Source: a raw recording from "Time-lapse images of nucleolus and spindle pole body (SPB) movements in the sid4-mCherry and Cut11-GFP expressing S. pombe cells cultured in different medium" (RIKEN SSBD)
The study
The depositors imaged living fission yeast (Schizosaccharomyces pombe) in five media to ask how nutrients affect movements in the nucleus. The media are YEA with 3% glucose, YEA with 0.04% glucose, YEA with 3% glucose plus NH4Cl, EMM and EMMG. Each medium was imaged on a single day.

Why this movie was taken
It is one of several fields in YEA with 3% glucose, taken here as the reference. It was not selected for any event. Green is Cut11-GFP (nuclear envelope). Magenta, taken about 5 s later, is a red marker of uncertain identity: the archive lists Sid4-mCherry (spindle pole body), but the dataset is named "nucleolus" and the body is about 1 µm wide, so it is probably nucleolar (inference). Overlap is white; cell bodies are faint background. Single panel, 512 × 512 px, 0.16 µm per pixel; 61 frames, 30 s apart, 0 to 30 min. Each frame is a maximum projection of 41 planes 0.2 µm apart, lightly smoothed, so depth is lost and envelopes may look like mottled discs. Contrast is fixed; bleaching and drift are uncorrected. Nine wholly black frames are missing files. No stimulus is recorded; temperature and time in the medium are unknown.

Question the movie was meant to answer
How, if at all, do the position and shape of the nuclear envelope and the red-marked body change over 30 min in this medium?

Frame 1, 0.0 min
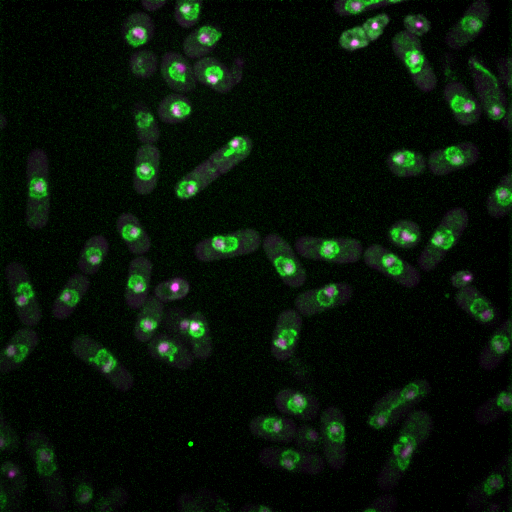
Each fission yeast cell here is a rod with a single nucleus, outlined by Cut11-GFP, a membrane nucleoporin that also gathers at the spindle pole body in mitosis. Other work shows that microtubule bundles push against the cell tips to keep the interphase nucleus central, while chromatin, the nucleolus and membrane supply help shape its envelope. Mitosis is closed: the spindle elongates inside an intact envelope, drawing it into a dumbbell. The movie tests how far envelope and red-marked body move under these forces in glucose-rich medium.

Most cells appear to be in interphase, with one nucleus near mid-cell. The marked body is a broad patch, often on one side of the nucleus, which fits a nucleolus better than a spindle pole body. The population is unsynchronised. Toward the lower right, one cell's two nuclear lobes remain joined by a narrow bridge, as in anaphase B, and at upper right a long, bent Cut11 bridge leads from a small daughter nucleus. A long cell above centre holds well-separated nuclei, so it has probably finished nuclear division. The bright bar beside one of them points toward the sister, with faint Cut11 traces between, so it could be a bridge remnant. Several other nuclei are lobed or carry a small bud, often with the marked body in the lobe. A few small cells have a compact marked body but no clear Cut11 rim, and may be unhealthy.

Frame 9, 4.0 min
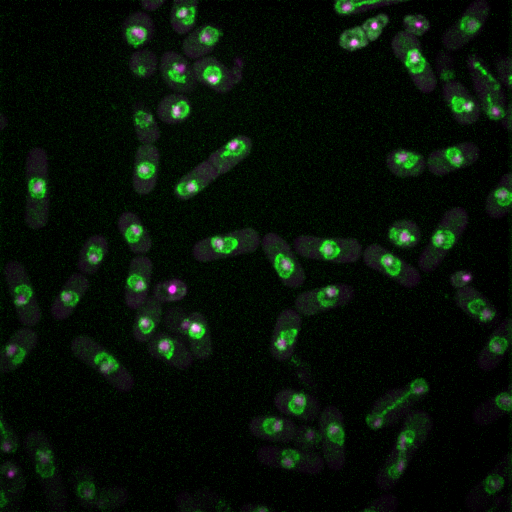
The clearest progress is in the dividing cells, where spindles are probably driving the nuclei apart. In the lower-right anaphase B cell, the lobe centres separate from about 6 to 8 µm while the Cut11-GFP bridge thins and the lobes round up at the cell ends. A continuous bridge at this length fits closed mitosis, with membrane redistributed along the spindle rather than the envelope dispersing. The cell beside it began as one irregular, multilobed nucleus and now has two masses about 5 µm apart. Its lobing was therefore probably early division. Its marked body first stretches into a bar along the division axis, then parts in two by 4 min, trailing toward the middle, as expected if nucleolar material is shared between daughters. At upper right, the long bent bridge kinks at 3.5 min and is broken by 4 min, so that cell is already ending nuclear division.

The binucleate cell's nuclei do not separate further but drift slightly together, from about 10.1 to 9.7 µm. The shortened bar points toward the sister, as a retracting bridge remnant would.

Most interphase nuclei hold position while their outlines fluctuate. The marked body usually keeps its side, suggesting that it is anchored within the nucleus.

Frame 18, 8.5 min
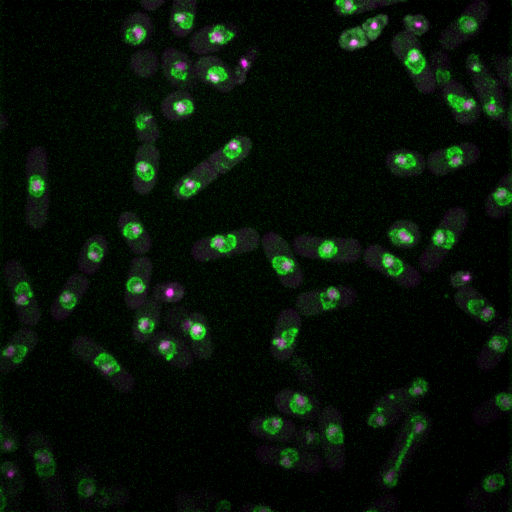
Three cells now show successive stages of late nuclear division. In the later-dividing cell at lower right, spindle elongation is probably driving anaphase B: its lobes separate from about 5 to nearly 10 µm, roughly 1 µm/min, drawing Cut11-GFP membrane into a bridge with red signal in each daughter. A bright Cut11 patch on its upper nucleus sits at the bridge side and disappears by 8.5 min, so it was probably folded membrane drawn into the bridge.

Its neighbour reaches about 8.8 µm at 6.5 min, then its nuclei recoil to about 8 µm as the bridge fails. That bridge bows, turns beaded from 6 min, and by 8.5 min leaves only isolated spots. At upper right, the broken bridge has shrunk to stubs on the daughters. In other work, pores in the bridge midzone keep Cut11 but lose their nuclear basket, before local envelope breakdown and spindle disassembly (PMC8967992). This fits, although Cut11 loss alone does not prove membrane fission.

The binucleate cell's upper bar disappears by 8.5 min, consistent with remnant absorption. The other nucleus briefly extends a point toward its cell tip, perhaps under microtubule force, then rounds. The pair has closed to about 9.3 µm. Interphase nuclei merely fluctuate.

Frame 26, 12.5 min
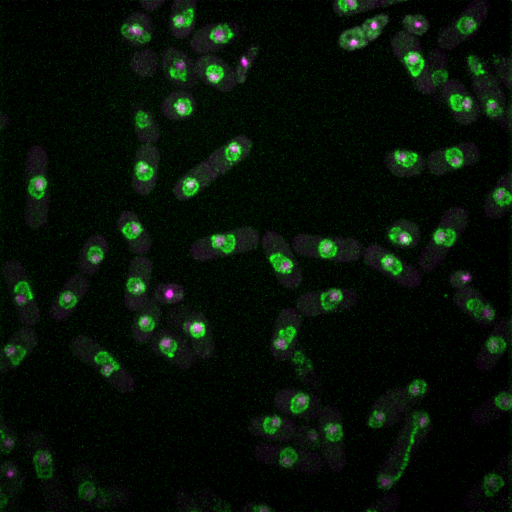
The later-dividing cell at lower right is reaching the end of anaphase B. Its daughter nuclei move from about 9.7 to 11 µm apart by 10.5 min, then gain little more, probably because the nuclei are nearing the cell tips or the spindle has stopped elongating. The Cut11-GFP bridge stays continuous but becomes bowed and beaded by 12.5 min. Its neighbour bent and beaded the same way before losing its bridge, so this bridge may be approaching resolution, though no break is visible yet.

In that neighbour, the last bridge spots fade to near background between 10.5 and 12.5 min. Its nuclei round up and hold about 8 µm apart, with no further recoil, as expected once they are mechanically independent. The binucleate cell's nuclei creep closer, to about 8.8 µm, as if recentring in each half of the cell.

Among undivided nuclei, one at lower left changes from an oval to two unequal lobes, with the marked body in the smaller. Early division is possible, but other nuclei keep a similar lobe around their marked body without separating. This favours local envelope bulging around the probable nucleolus. Below centre, a nucleus draws out a thin point at 11–11.5 min and has lost it by 12.5 min.

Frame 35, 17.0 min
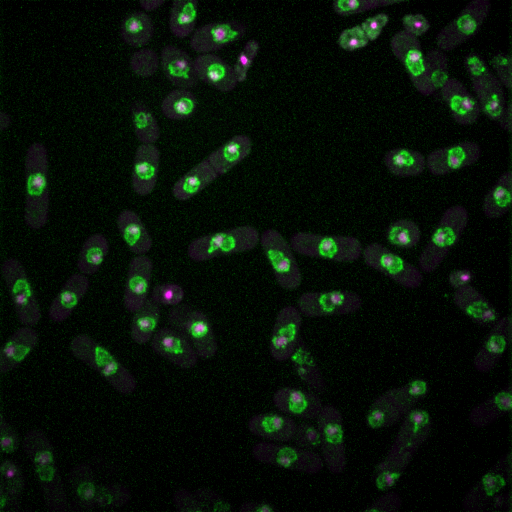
The later-dividing cell at lower right now resolves its nuclear bridge, ending closed mitosis as its neighbour did. The Cut11-GFP bridge bows and beads through 15 min, has clear gaps by 15.5 min, and by 17 min is reduced to a few faint spots and short tails on the daughters. Slow bending and beading followed by loss within about 2 min fits spindle breakdown plus local dismantling of bridge envelope, although Cut11 alone cannot show membrane sealing. The daughters stay about 11 µm apart, and their fuller, brighter rims suggest that some bridge membrane is reabsorbed.

Elsewhere, the central cell's nucleus puts out a point toward one cell tip at 15.5 min, largely loses it by 16 min, then extends a longer one by 17 min. Microtubule force on slack envelope is likely, but not visible here. The far lower-left nucleus tapers away from its marked body at 15–16 min, then by 17 min shows two lobes about 2.5 µm apart. It has had a slight waist, with the marked body in the same lobe, since the first frame, so this is probably a deepening of an existing fold rather than a new division.

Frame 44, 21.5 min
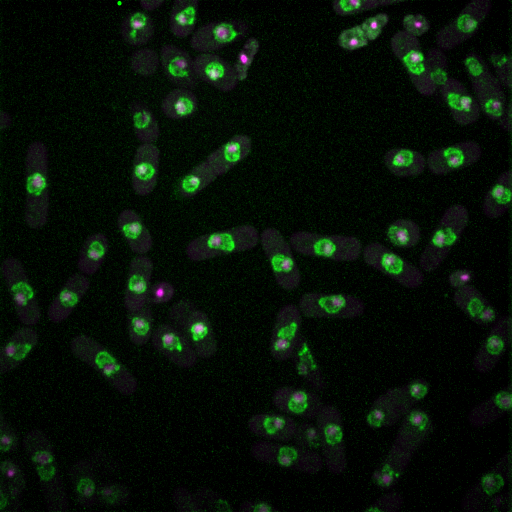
The nuclei that have not divided keep remodelling their envelopes without separating. The far lower-left nucleus still has two lobes about 2.4 µm apart, nearly as at 17 min. The earlier anaphase lobes parted at roughly 1 µm/min, so early division now looks unlikely there. A nucleus near the right edge has carried its marked body in a lobe since the start; the neck softens at 19–20 min and sharpens again by 21.5 min. Below the field's centre, another nucleus extends a side bud at 18.5 min, then narrows to a neck between its main part and a lobe holding the marked body. Local bulging around the probable nucleolus fits both.

The central nucleus withdraws its point by 18.5 min, though a notch beside its marked lobe remains, as expected for a transient pull or push on slack envelope.

In the binucleate cell, whose nuclei have closed to about 8 µm, the lower tip is caught shifting during the 21.5 min exposure, possibly the start of cell separation.

The later-dividing cell's daughters stay 10–11 µm apart. Both keep bridge remnants: the upper nucleus has a bright nub facing its sister, while the lower becomes irregular with Cut11 spots beside it.

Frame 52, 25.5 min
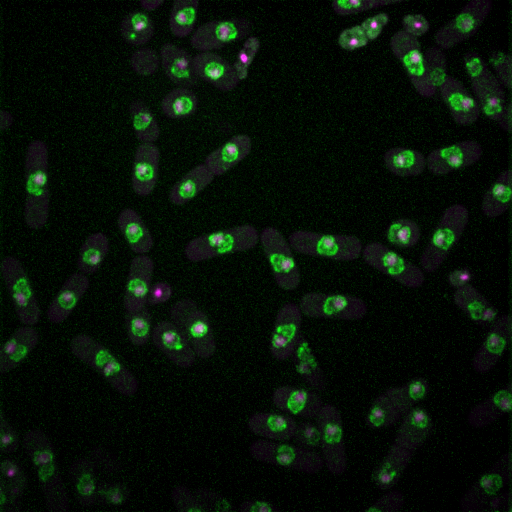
The binucleate cell probably completes cell separation. Its lower daughter first jerks inward by nearly 1 µm at 22 min, then swings outward with its nucleus by 24 min, while the waist between the cells narrows from about 3.5 to 2.9 µm; the nuclei go from about 8 to 9 µm apart. Abrupt movement of a whole daughter with lasting sharpening of the waist fits splitting of the septum, with turgor rounding the new ends, rather than renewed spindle elongation. The daughter probably tilted in between, and the septum itself is not labelled.

The undivided nuclei keep deforming reversibly. The central nucleus deepens the notch beside its marked lobe at 23–24 min, fills out at 25 min and indents again by 25.5 min. Further right, a nucleus that pointed toward one tip at 20 min points toward the other at 23 min, then shortens. A long cell at the left extends a thin bud at 24–24.5 min and has withdrawn it by 25 min. The right-edge and far lower-left lobes do not separate further, so division there is increasingly unlikely.

In the later-dividing cell, the upper daughter absorbs its remnant by 25.5 min, but the lower keeps a bright Cut11 spot at its uneven rim.

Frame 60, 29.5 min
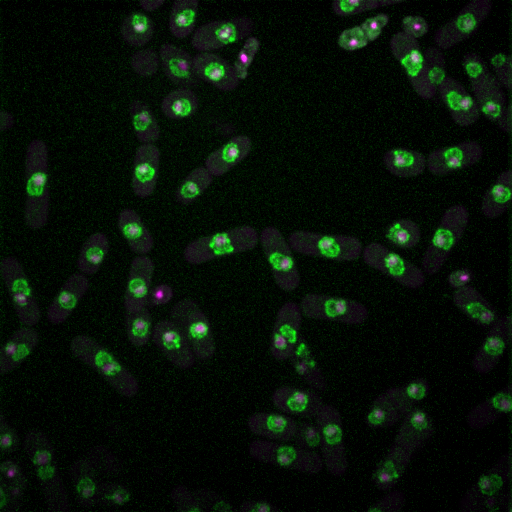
The undivided nuclei keep remodelling their envelopes reversibly, which argues against division in the doubtful cases. The right-edge nucleus repeatedly softens and sharpens the neck around its marked lobe and ends as one elongated outline at 29.5 min. The far lower-left nucleus is pear-shaped at 27 min, then two-lobed again at about the same 2.4 µm spacing. Below centre, the marked lobe swings apart, closes up at 28 min and separates slightly again, without sustained anaphase-like extension. The marked body usually travels with its lobe, as expected for a nucleolus tethered to a soft envelope.

The central nucleus changes most. It shortens from a long two-lobed shape to a compact, angular one by 28–29 min, and its marked body swings by roughly 40° from facing a cell tip to facing the cell's flank. Body and envelope turning together suggest that the nucleus rolls as well as deforms. Further right, a nucleus tapers at 28.5–29 min and is shorter by 29.5 min. Such brief changes fit intermittent microtubule or chromatin forces, though neither is labelled.

In the later-dividing cell, a Cut11 spot persists at the lower daughter's rim through 29.5 min, while the upper daughter is a smooth oval. The separated cells' nuclei remain about 9 µm apart.

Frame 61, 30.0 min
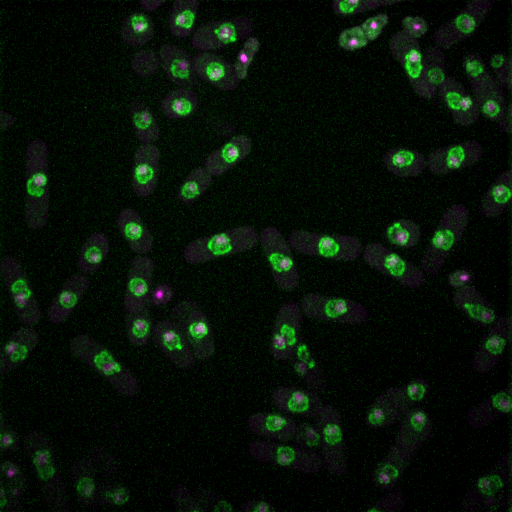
The undivided nuclei are still reshaping soft envelopes in place. At far lower left, the deep neck fills out within 30 s and Cut11-GFP outlines one elongated nucleus with only a shallow waist, strengthening the case for reversible lobing rather than division. The central nucleus rounds from its angular shape, while in the long cell at the left the lobe around the marked body becomes more distinct. Opposite changes in different cells suggest local forces and membrane slack, not a shared response.

In the later-dividing cell, the bright spot beside the lower daughter is no longer separate; Cut11 forms an open arc around the nucleus with the marked body at one end, perhaps as the remnant joins the envelope. The sisters are still about 10 µm apart. One frame cannot show that this lasts.

Over 30 min, division and cell separation cause the large nuclear displacements; other nuclei mostly hold position while their shapes fluctuate. The red-marked body usually moves with its part of the envelope, and in the central cell it turned with the nucleus, supporting an anchored nucleolus. Whether nutrients alter this needs the other media.

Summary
Fission yeast divides its nucleus inside a closed envelope. In other work, the elongating spindle stretches this envelope into a dumbbell, and local dismantling of pores and envelope in the bridge then frees the daughters (PMC8967992). Cut11-GFP follows that sequence here, although spindle and membrane sealing are not visible. At upper right, a long bent bridge breaks by 4 min. At lower right, one cell is already in anaphase B at 0 min, reaches nearly 9 µm at 6.5 min, recoils to 8 µm as its bridge fails, and has lost most of it by 8.5 min. Its neighbour goes from a multilobed nucleus at 0 min to a dumbbell nearly 10 µm long at 8.5 min, and its bridge breaks up between 15 and 17 min. The binucleate cell probably splits its septum between 21.5 and 24 min.

Nuclei that do not divide mostly stay in place, while their envelopes bulge, neck and fill out again over half a minute to several minutes. Microtubule force, chromatin and spare membrane are probable causes. The marked body usually moves with its lobe, as expected for a tethered nucleolus.

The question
The movie answers this partly. Division gives the large changes: daughter nuclei separate to 8–11 µm, and in the later-dividing lower-right cell the marked body stretches into a bar and parts in two by 4 min. In the binucleate cell the nuclei move back toward each other, from 10 to 8 µm by 22 min, then step apart to 9 µm as the cells separate. Undivided nuclei shift little but change shape. The central nucleus forms and loses points, then shortens and turns after 25 min, carrying its marked body from the tip-facing side to the flank; the far lower-left nucleus has a waist from the start that repeatedly deepens and fills. The red-marked body stays broad and usually keeps its side of the nucleus. Its own shape changes are poorly resolved, and projection, tilting cells, uncorrected drift and the 5 s delay limit small displacements. The marker's identity remains inferred, and a nutrient effect needs the other media.

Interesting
1. Several nuclei carry the marked body in a distinct lobe, some from the first frame; it is clear at 30 min in the upper-right and below-centre cells. The envelope over the nucleolus may be softer or have more membrane; other work finds fewer nuclear pores there (PMC8967992), so Cut11 may under-report this rim. The association is fairly sure, the cause is not. Image a confirmed nucleolar marker in 3D, with and without microtubule depolymerisation or altered lipid synthesis.

2. In the later-dividing cell, both daughters keep a Cut11 remnant of the bridge, but the upper absorbs its nub by 25.5 min while the lower keeps a bright spot and an irregular rim through 29.5 min. Bridge membrane may be inherited or absorbed unequally. This is one cell, so confidence is low. Score many divisions with a membrane marker and a nuclear import reporter, which would also test sealing.

3. A small cell left of centre keeps a compact, bright red body without a clear Cut11 rim, and its outline shrinks from 0 to 30 min. It could be dying or tilting upright; I cannot tell which. Test with a viability dye and the original z-stacks.

